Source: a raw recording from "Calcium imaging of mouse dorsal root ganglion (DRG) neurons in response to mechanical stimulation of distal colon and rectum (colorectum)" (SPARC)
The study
The authors keep mouse colorectum, spinal nerves and DRGs (T12 to S1) connected ex vivo in 32–34°C Krebs solution, stimulate the colorectum mechanically, then chemically, and image the ganglia to find which neurons respond and where they lie.

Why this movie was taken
It is one of many recordings covering several spinal levels and mice. It shows an L5 ganglion of mouse 20200826 (zymosan group; sex and age not given). VGLUT2 sensory neurons express the calcium sensor GCaMP6f (brighter when calcium rises). The stimulus, inferred from the file name, is probably graded colorectal distension (15 to 60 mmHg); onset times are not recorded. Left: widefield fluorescence, reduced in size. Right: the aligned field, showing each spot's rise over baseline relative to its surroundings (black none, white 6%), lightly smoothed; it hides field-wide changes, and movement, focus shifts or debris can light it up. Only one frame in 7 of 1225 was kept (175 frames), so brief events can be missed. No time stamps or reliable scale; complete recordings in this series last about 30 to 35 s. Only a small share of neurons serve the colon.

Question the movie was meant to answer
Do any neurons in this ganglion change their calcium signal during the probable distension, and if so, where and when?

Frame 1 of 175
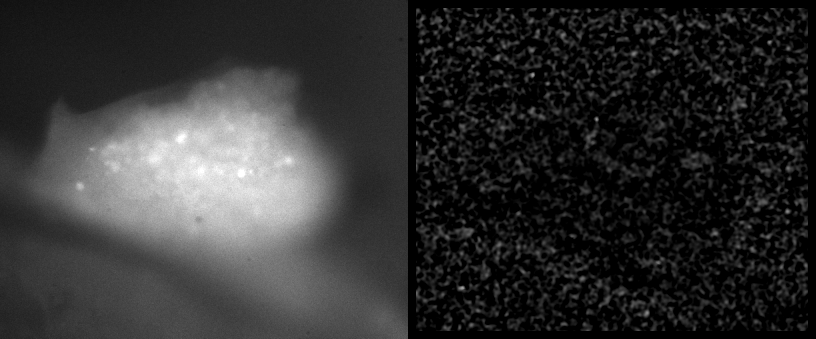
This L5 ganglion houses the cell bodies of sensory neurons whose single axon splits, one branch running out to the body and the other into the spinal cord. In colonic afferents, stretch of the gut wall opens mechanically gated channels in the endings. The resulting spikes travel up the nerve and can invade the soma, where voltage-gated calcium channels open and GCaMP6f brightens within a fraction of a second, then fades more slowly as calcium is cleared. The probable distension therefore asks which somata receive gut input. In an earlier recording study of this kind of preparation, only 7 of 791 colorectal afferents found in L5 to S1 lay in L5, and all seven were high-threshold (PMC6513768), so few or no responders would be unsurprising here. Zymosan is used to inflame the colon and can sensitise such afferents, but this movie alone cannot test that.

At the start the ganglion appears to be at rest. Packed somata give a diffuse glow, blurred by out-of-focus layers, and about a dozen stand out. Their steady brightness probably reflects more indicator, higher resting calcium or a shallower position, and is not evidence of firing. The rise map is mostly fine speckle, with faint patches, about 1% above baseline, over the brightest soma and one near the blunt end. A single frame cannot tell a calcium rise from a standing offset, so no neuron is detectably active yet.

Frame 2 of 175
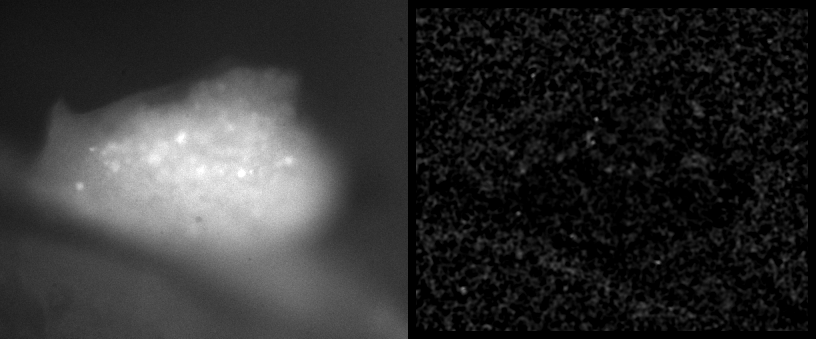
The ganglion remains at rest, with no soma showing a convincing calcium rise. The same somata stand out at nearly the same brightness, supporting the idea that their glow is a standing property rather than a burst of firing. The rise map carries a faint, broad patch around the bright soma near the ganglion's blunt end and weak patches over other resting-bright somata, but the blunt-end patch was already there in the previous frame and has not grown. Tiny points lie on the brightest soma, toward the ganglion's upper edge, and just above it. They are much smaller than a cell body, and points at the same camera positions appear in recordings of other fields and another ganglion, so they are specks on the optics and not calcium entry.

If this recording has the usual length for the series, only about 0.2 s has passed. GCaMP6f could begin to brighten in that time, so any colonic afferents here are probably silent, not yet stretched, or firing too little to raise somatic calcium detectably.

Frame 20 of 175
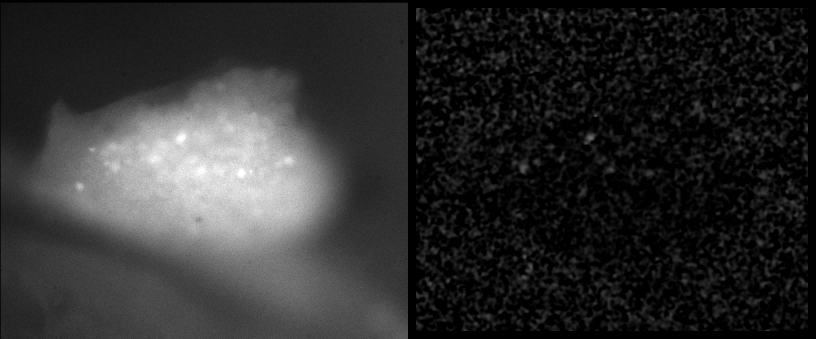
The ganglion is pulled slightly out of place early in this stretch and then held there, while its neurons stay silent. The shift begins near frame 8, takes two or three sampled frames and then persists, by about a third of a cell body's width. In an L6 recording from the same dataset whose name states distension, somata flash at frame 8, and a second recording of this L5 ganglion shifts then too. The movement therefore probably marks the first pressure step, expected to be 15 mmHg, with the filling gut tugging on the attached nerve.

No soma here makes the quick climb and slower fade of a spike burst. The brightest soma, toward the upper edge, holds a weak, roughly soma-sized rise of about 1%, and several other resting-bright somata carry similar or fainter offsets. All were present before the shift and none jumps clearly with it, so a shared slow offset, such as the start of bleaching or focus drift, explains them better than firing. The tiny points fade because they are optical specks whose place relative to the tissue has changed. A silent L5 at the lowest pressure fits earlier work, where all L5 colorectal afferents responded only at 30 mmHg or more (PMC6513768).

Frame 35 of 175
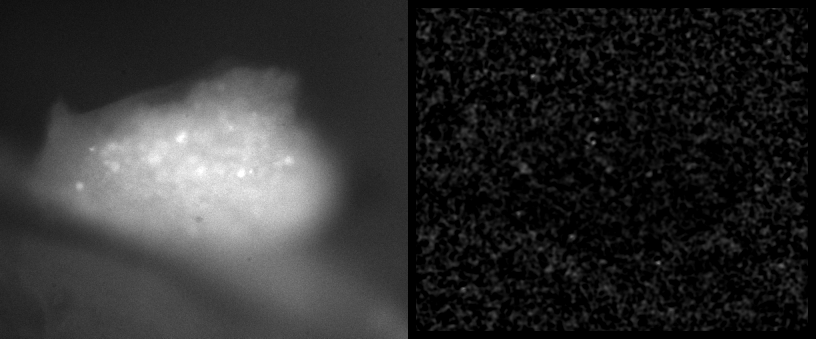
The first pressure step probably ends during this interval, and the ganglion springs back without any neuron detectably responding. Its displacement is held until frame 31, then lost within one sampled frame. That is about 24 sampled frames after it began, roughly 4 to 5 s if the recording has the usual length, which matches the 5 s steps used in earlier work with this kind of preparation (PMC6513768). A hold of this length favours gut pressure over chance bath flow.

The brightest soma keeps its weak rise while the ganglion is displaced. On release the patch breaks into tiny points, and similar points sharpen just above it and outside the ganglion. Specks on the optics lie over this soma's lower edge and stay still while the tissue moves beneath them, so the break-up reports the return movement rather than calcium. The resting-bright soma toward the tapered end shows only a faint, fluctuating patch. Some afferents can fire when pressure falls, but no soma brightens at this release.

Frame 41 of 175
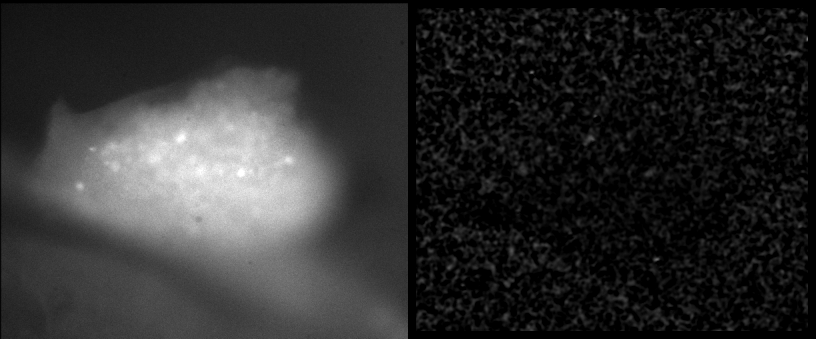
After a pause of about 1.5 s the ganglion is displaced again, probably as the second pressure step begins, and no neuron has yet responded. It rests near its undisturbed position until frame 39, then moves at frames 40 and 41, further than on the first step. Somata flash at frame 40 in the L6 distension recording from the same dataset, so the timing fits a rise in gut pressure, expected to be 30 mmHg.

The points at the brightest soma and outside the ganglion persist through the pause and fade together as the tissue moves. They are specks on the optics, so their shared timing reports displacement and not neurons. As the specks shift off the brightest soma, it again carries a faint patch, no stronger than before. The resting-bright soma toward the tapered end stays within its usual flicker. Only a few tenths of a second have passed since this movement began, so a slow response could still follow.

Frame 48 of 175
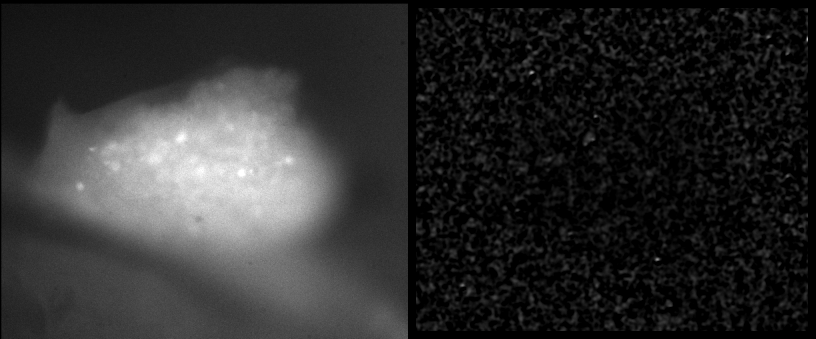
The ganglion is held in its second displaced position throughout this interval, a little over 1 s, and still no neuron detectably responds. At the pressure expected here, 30 mmHg, high-threshold colorectal afferents should start to fire, and L5's few known ones are of that class (PMC6513768). Responding L6 neurons in the same dataset brighten by about 4 to 6% at this moment, whereas the brightest soma here gains well under 1%.

That soma's weak rise strengthens slightly as the tissue moves, then wavers and ends close to where it began. Its own brightness hardly changes; its surroundings dim slightly as the ganglion shifts and specks on the optics slide off its lower edge, so displacement explains the gain better than spikes. The faint patches toward the tapered end dim into the speckle. Points returning outside the ganglion and above the brightest soma are the same fixed specks. A weak response cannot be ruled out, but a burst as strong as those in L6 did not occur.

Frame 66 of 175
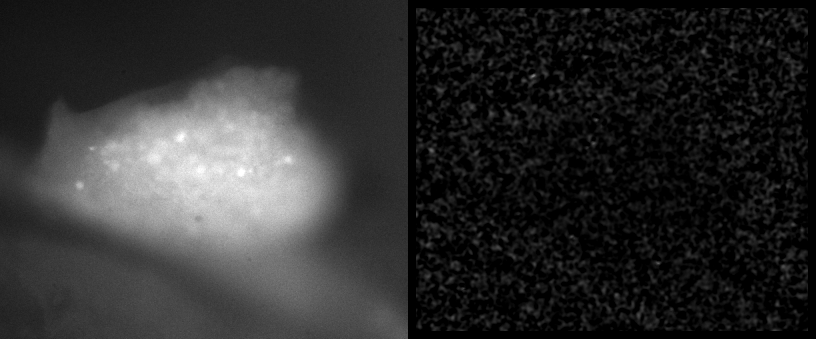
The second displacement is held until frame 64 and then released, and no neuron detectably responds to the hold or the release. It has lasted about 24 sampled frames, like the first, so a second pressure step of roughly 4 to 5 s has probably just ended. The equal durations strengthen the case that gut pressure, not random bath flow, moves this ganglion.

The brightest soma keeps its weak rise without climbing, then loses most of it as the ganglion springs back over the last two frames. Calcium clearance alone could dim GCaMP6f within a few tenths of a second, but here the fade coincides with the tissue's return and with weakening of the fixed optical specks above that soma and outside the ganglion. Movement therefore explains it better than the end of a burst. No other soma climbs, so sustained firing through this step is unlikely in any neuron visible here, though weak or brief firing could be missed.

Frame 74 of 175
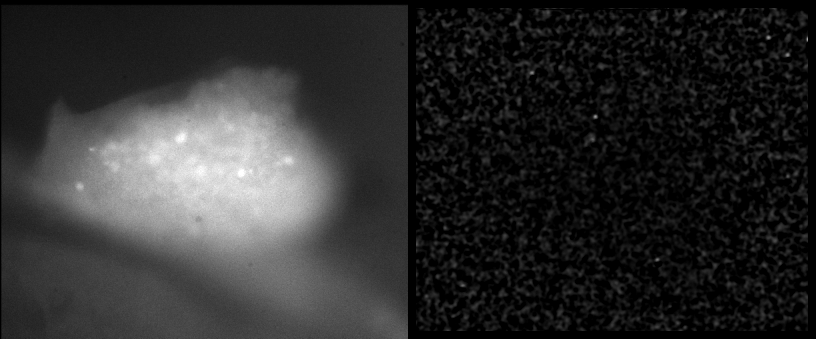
A third displacement begins at the end of this interval, probably the third pressure step, and no neuron has responded by then. The ganglion rests for about 1.5 s, then shifts at frames 73 and 74, further than before. The interval between onsets repeats that between the first two, and the L6 distension recording shows a soma flash at frame 73. The expected pressure is 45 mmHg, well into the range that excites high-threshold afferents.

During the pause the brightest soma's signal is a small crescent, which softens and returns as a faint patch once the ganglion has moved. Calcium diffusing through the cytoplasm should brighten the whole soma. The crescent instead comes from specks on the optics lying over its lower edge. Points outside the ganglion nearly vanish as the tissue passes through its intermediate position and reappear at the new one, as fixed specks should. No soma climbs, but the step has only just begun, so a response could still follow.

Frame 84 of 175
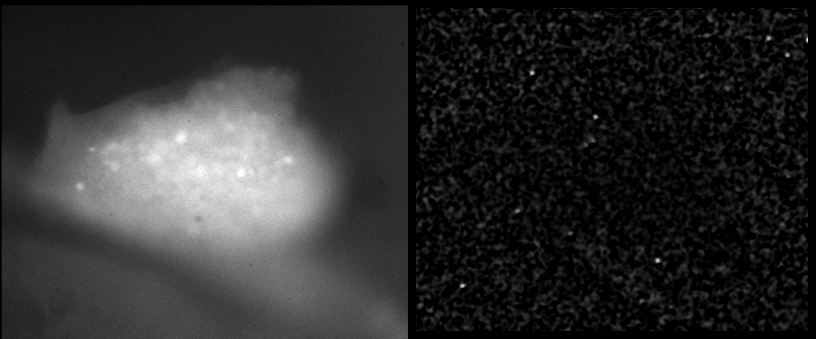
The ganglion is held in its third displaced position, and no neuron answers the start of this probable 45 mmHg step. Just under 2 s passes if the recording has the usual length, ample time for GCaMP6f to report a burst. No soma makes a fast climb, although responding L6 neurons in the same dataset brighten by several per cent at the start of this step.

The brightest soma's faint patch shrinks to a compact point and then a short streak across its lower edge. Two specks on the optics lie there, and points at the same camera positions appear in another recording of this ganglion in which that soma lies elsewhere. They are therefore not calcium in the cell. The stronger points on the nerve side, above that soma and at the lower margin near the tapered end are further specks, uncovered together because the tissue has moved further. Somata stay about as sharp as before, so defocus is unlikely to hide a strong response.

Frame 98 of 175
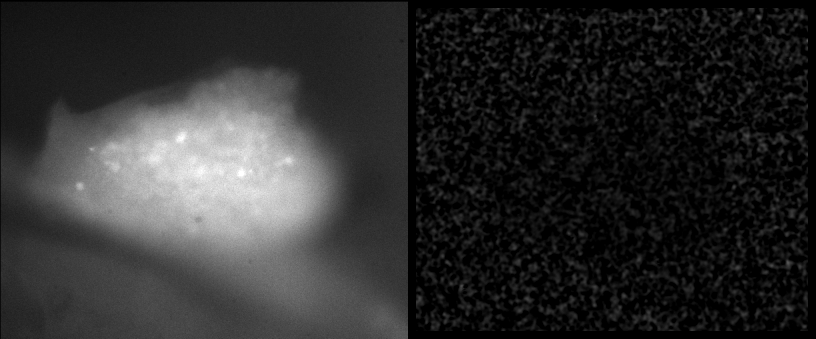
The third probable pressure step ends late in this interval, and the ganglion springs back without a detectable response in any neuron. The displacement is held to frame 96 and mostly lost by frame 98, so it too lasted about 24 sampled frames, or 4 to 5 s. No soma brightens during the rest of the hold or at the release, although gut afferents can fire when pressure changes in either direction.

The brightest soma's streak dwindles to a faint, flickering remnant, and by the end no whole-cell rise remains. The optical specks over its edge, at the lower margin and outside the ganglion lose their points together as the tissue moves back. By now the weak offsets on other resting-bright somata have also sunk into the speckle. A decline shared by many somata, regardless of the pressure steps, is more likely bleaching or slow focus drift than calcium clearing in one cell. Any colonic afferents here remain undetected.

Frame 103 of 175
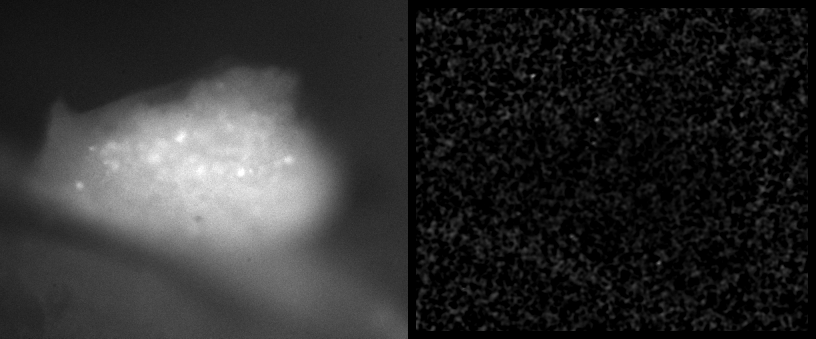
The ganglion rests between probable pressure steps, settling the last part of the way toward its undisturbed position over this interval, about 1 s. No neuron detectably responds. No soma gains a whole-cell rise, and the brightest one stays at noise level, so it shows neither spike-driven calcium entry nor a return of its earlier weak signal.

The familiar points come back, first just above that soma, then outside the ganglion. They are specks on the optics, and they reappear because the tissue has moved back to its rest position relative to them. In earlier rests the brightest soma carried a weak signal that is now missing. Its loss fits the slow decline shared with other resting-bright somata, from bleaching or focus drift, although clearance of a very small calcium elevation cannot be excluded. The somata look as sharp as before, so defocus is unlikely to hide a strong response.

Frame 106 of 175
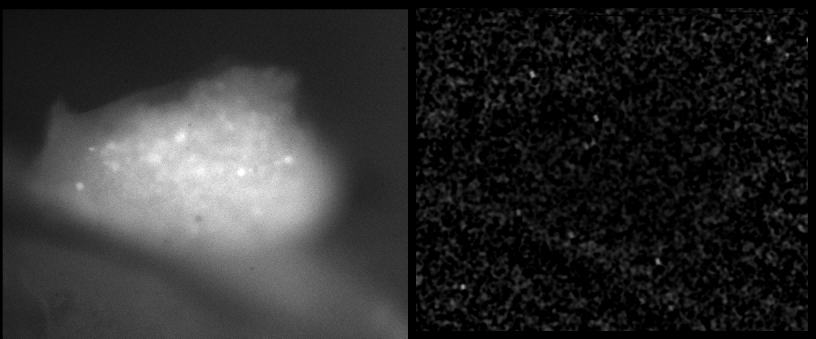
The ganglion is pulled abruptly and much further than before, probably as the fourth pressure step begins. Nearly all of the movement happens between frames 105 and 106, and it displaces the ganglion by close to one cell body's width, roughly twice the third step. This onset comes one more regular interval after the last, and somata flash at frame 105 in the L6 distension recording from the same dataset. A rise in gut pressure, expected to be 60 mmHg, is therefore the likeliest cause.

No neuron responds within this half second. Points sharpen outside the ganglion, just above the brightest soma and along the lower margin, as fixed specks on the optics are uncovered by the movement. The brightest soma gains only small fragments from specks at its lower edge, not the whole-cell rise that spike-driven calcium entry should give. GCaMP6f brightening could lag the stimulus by a sampled frame or two, so a response is still possible.

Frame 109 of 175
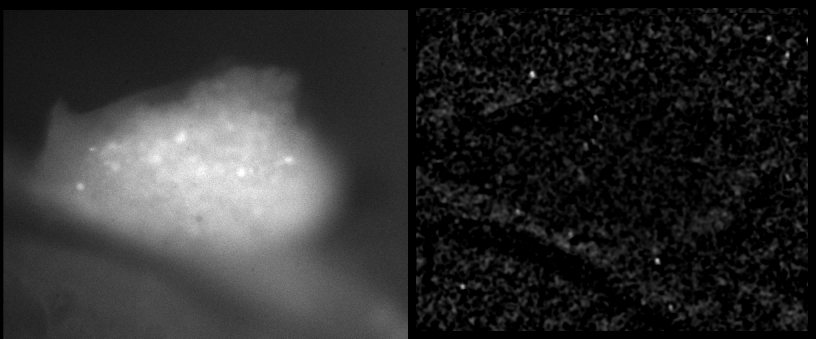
The ganglion is held at its largest displacement, about one cell body's width, and is slightly deformed, while no neuron shows a convincing response. Broad bands strengthen over the first frames after the pull: a weak rise along the lower margin, a relative drop in the adjoining dark groove, and paired light and dark streaks at the upper edge near the tapered end. The ganglion and the tissue beneath it have moved by different amounts, the difference being about a fifth of a cell body's width, so aligning one leaves the other offset. Calcium entry would outline individual somata rather than these boundaries.

About half a second has passed since the pull, enough for GCaMP6f to start brightening, and in L6 of the same dataset neurons have already flashed by several per cent. Here the brightest soma keeps only speck fragments. A faint oblique patch near a neighbouring resting-bright soma appears with the bands and weakens by the end. It is not clear evidence of a burst, though a weak response could be masked by the movement.

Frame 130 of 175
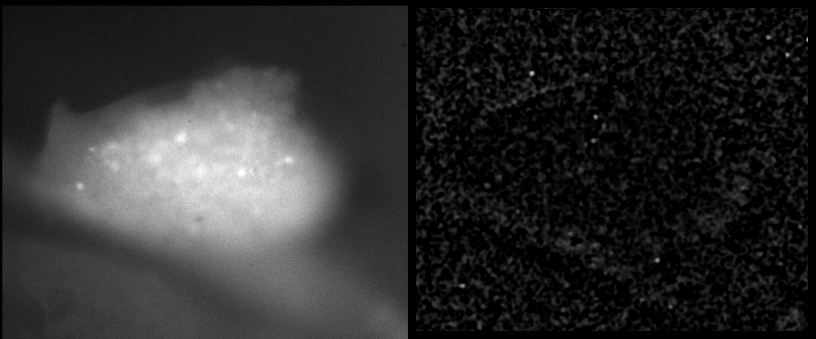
The ganglion is held displaced and deformed until frame 129, then starts to spring back, and no neuron gives a convincing response to this strongest pull. The hold again lasts about 24 sampled frames, or 4 to 5 s. It is the fourth and largest of a regular series, as expected for pressure steps of 15, 30, 45 and 60 mmHg. The boundary bands stay roughly constant through the hold and weaken at the release, and a broad, two-lobed rise along the blunt end follows the rim in the same way. Mechanical pull explains these better than calcium.

The brightest soma ends a little dimmer relative to its surroundings, the opposite of a response. One resting-bright soma near the blunt end stands about 1 to 1.5% above its immediate surroundings during the hold. That is largely because the surroundings dim, and the change follows the displacement with no sharp onset, so it is weak evidence. L6 neurons of the same dataset reach about 4% or more. A strong or sustained response to the probable 60 mmHg step is unlikely here, though weak or very brief firing could be missed.

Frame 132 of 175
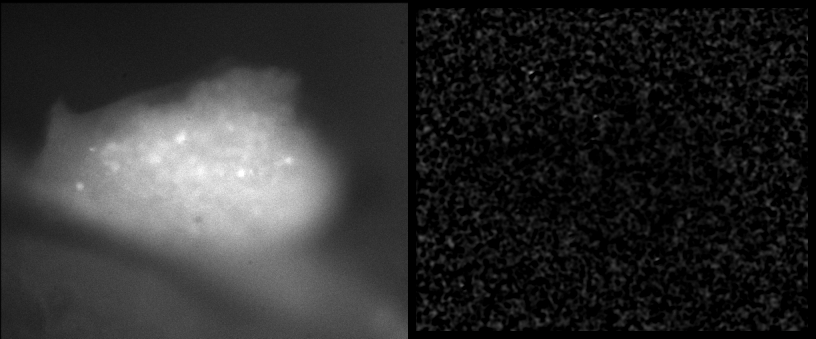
The ganglion continues to spring back as the probable fourth pressure step is released, and no neuron detectably responds. Over about 0.4 s it recovers much of its displacement, but about a third remains at the end, so the tissue relaxes more slowly than after the smaller pulls. The remaining rise along the lower margin and the two-lobed rise at the blunt end sink into the speckle, and the points from optical specks shrink to slivers at the same time. Calcium clearance would dim each neuron at its own rate, so mechanical recovery explains the shared fade better.

In the L6 distension recording of the same dataset, two somata peak at about 5% at frame 131, as pressure falls. No soma here does so. With the bands gone, no whole-soma rise is left beneath them, and the brightest soma loses nearly all its fragments. A sustained response hidden by the deformation is therefore less likely, though a brief one could already have decayed.

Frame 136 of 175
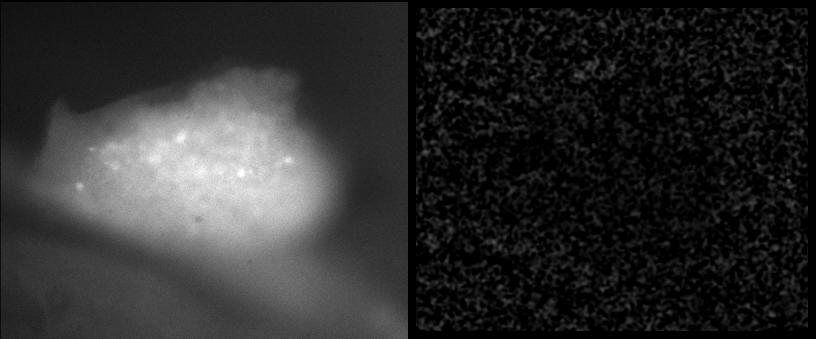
The ganglion is still relaxing toward its rest position, with about a quarter of the fourth displacement left at the end of this interval, a little under 1 s. Slow recovery of this kind fits stretched nerve and connective tissue creeping back after a strong pull. No neuron detectably responds meanwhile. The last points from optical specks fade within the first few sampled frames, and the boundary bands do not return. The brightest soma stays at noise level, and the other resting-bright somata keep their usual glow and sharpness.

A faint, diffuse patch gathers at the upper edge by the end, but it is barely above the speckle and lies where no distinct somata are visible, so it is not a convincing neuronal response. A strong discharge as pressure fell should have brightened somata by now. None does, although weak or brief firing could still be missed.

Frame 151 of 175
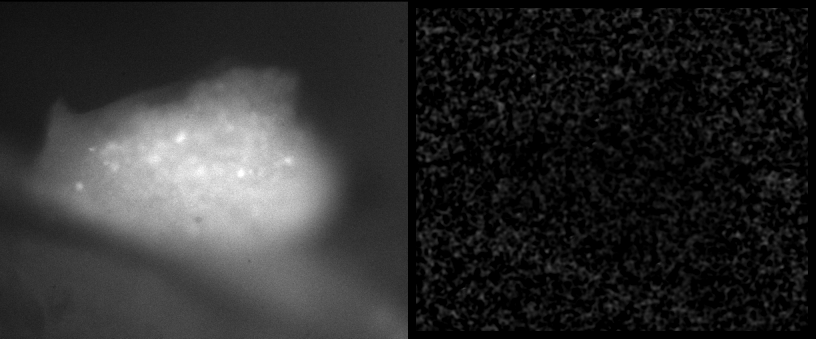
The ganglion is nearly still, with about a fifth of the last displacement remaining, and no neuron detectably responds over this interval, roughly 2.5 to 3 s if the recording has the usual length. No soma brightens as a whole, and the resting-bright somata keep their sharpness, so defocus is unlikely to be hiding a strong burst. The whole ganglion continues its slow, slight dimming, as expected from bleaching. The diffuse patch at the upper edge comes and goes early on and is lost, which supports reading it as noise.

Later, tiny points flicker at the edge of the brightest soma and just above it. These are the optical specks at those places, reappearing as the tissue creeps back toward rest. A faint patch in the background beyond the blunt end fluctuates and is a little clearer at the end, but no somata are visible there.

The quiet after the fourth probable pressure step argues against a delayed or lasting after-discharge in these neurons. Weak or brief firing could still be missed.

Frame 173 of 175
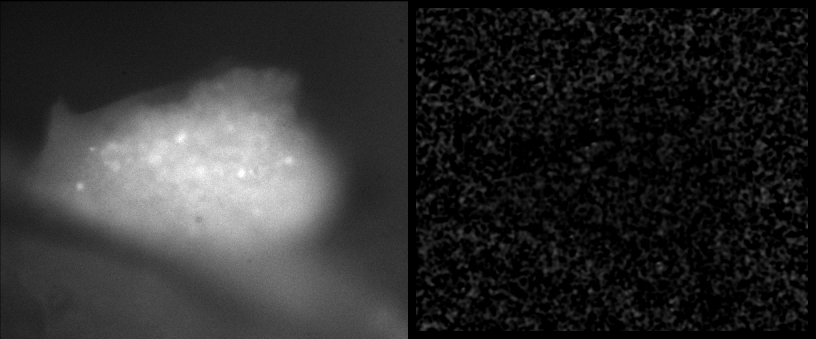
The ganglion remains quiet almost to the end of the recording, with no detectable sensory response over roughly 4 s, and it creeps a little closer to its rest position. The familiar points return over the nerve-side tissue, outside the ganglion and just above the brightest soma, and they waver without spreading. They are specks on the optics, more exposed as the tissue nears its original place. The brightest soma gains a short, thin streak toward its lower edge at the end, where two of these specks lie, and it does not fill the cell as spike-driven calcium should. The background patch beyond the blunt end fades and flickers, so nothing is building there.

So far, four graded pulls have moved this ganglion and no neuron has shown a convincing calcium rise to any of them. Its visible neurons may not serve the colon, or distension may have driven them too weakly or briefly to detect. Colorectal afferents are rare in L5 (0.9% of those found in L5 to S1 in PMC6513768), so this outcome is expected, but one silent focal plane does not show that the whole ganglion lacks them.

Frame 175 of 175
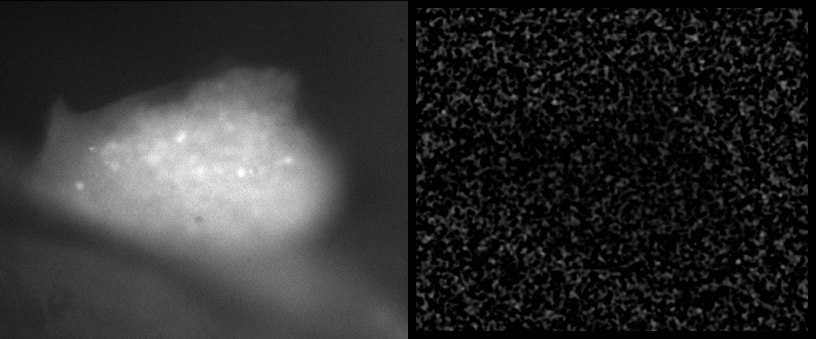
The ganglion ends the recording quiet, with no detectable sensory response over the last 0.4 s or so, if the recording has the usual length. The brightest soma keeps its thin streak for one more sampled frame without filling in, then loses it in the last. Spike-driven calcium would have spread through the cell, and the streak lies where specks on the optics cross its lower edge. The speckle strengthens everywhere in that final frame, including where there are no somata, probably from less averaging at the recording's end, so the loss cannot be read as calcium clearing or tissue settling.

Across the whole movie, the clearest events are four regular, increasingly large displacements of the ganglion, probably the four distension steps pulling on its nerve. No soma shows a convincing calcium rise to any of them. That fits an L5 ganglion with few or no colonic afferents in this focal plane, but weak or brief firing remains possible.

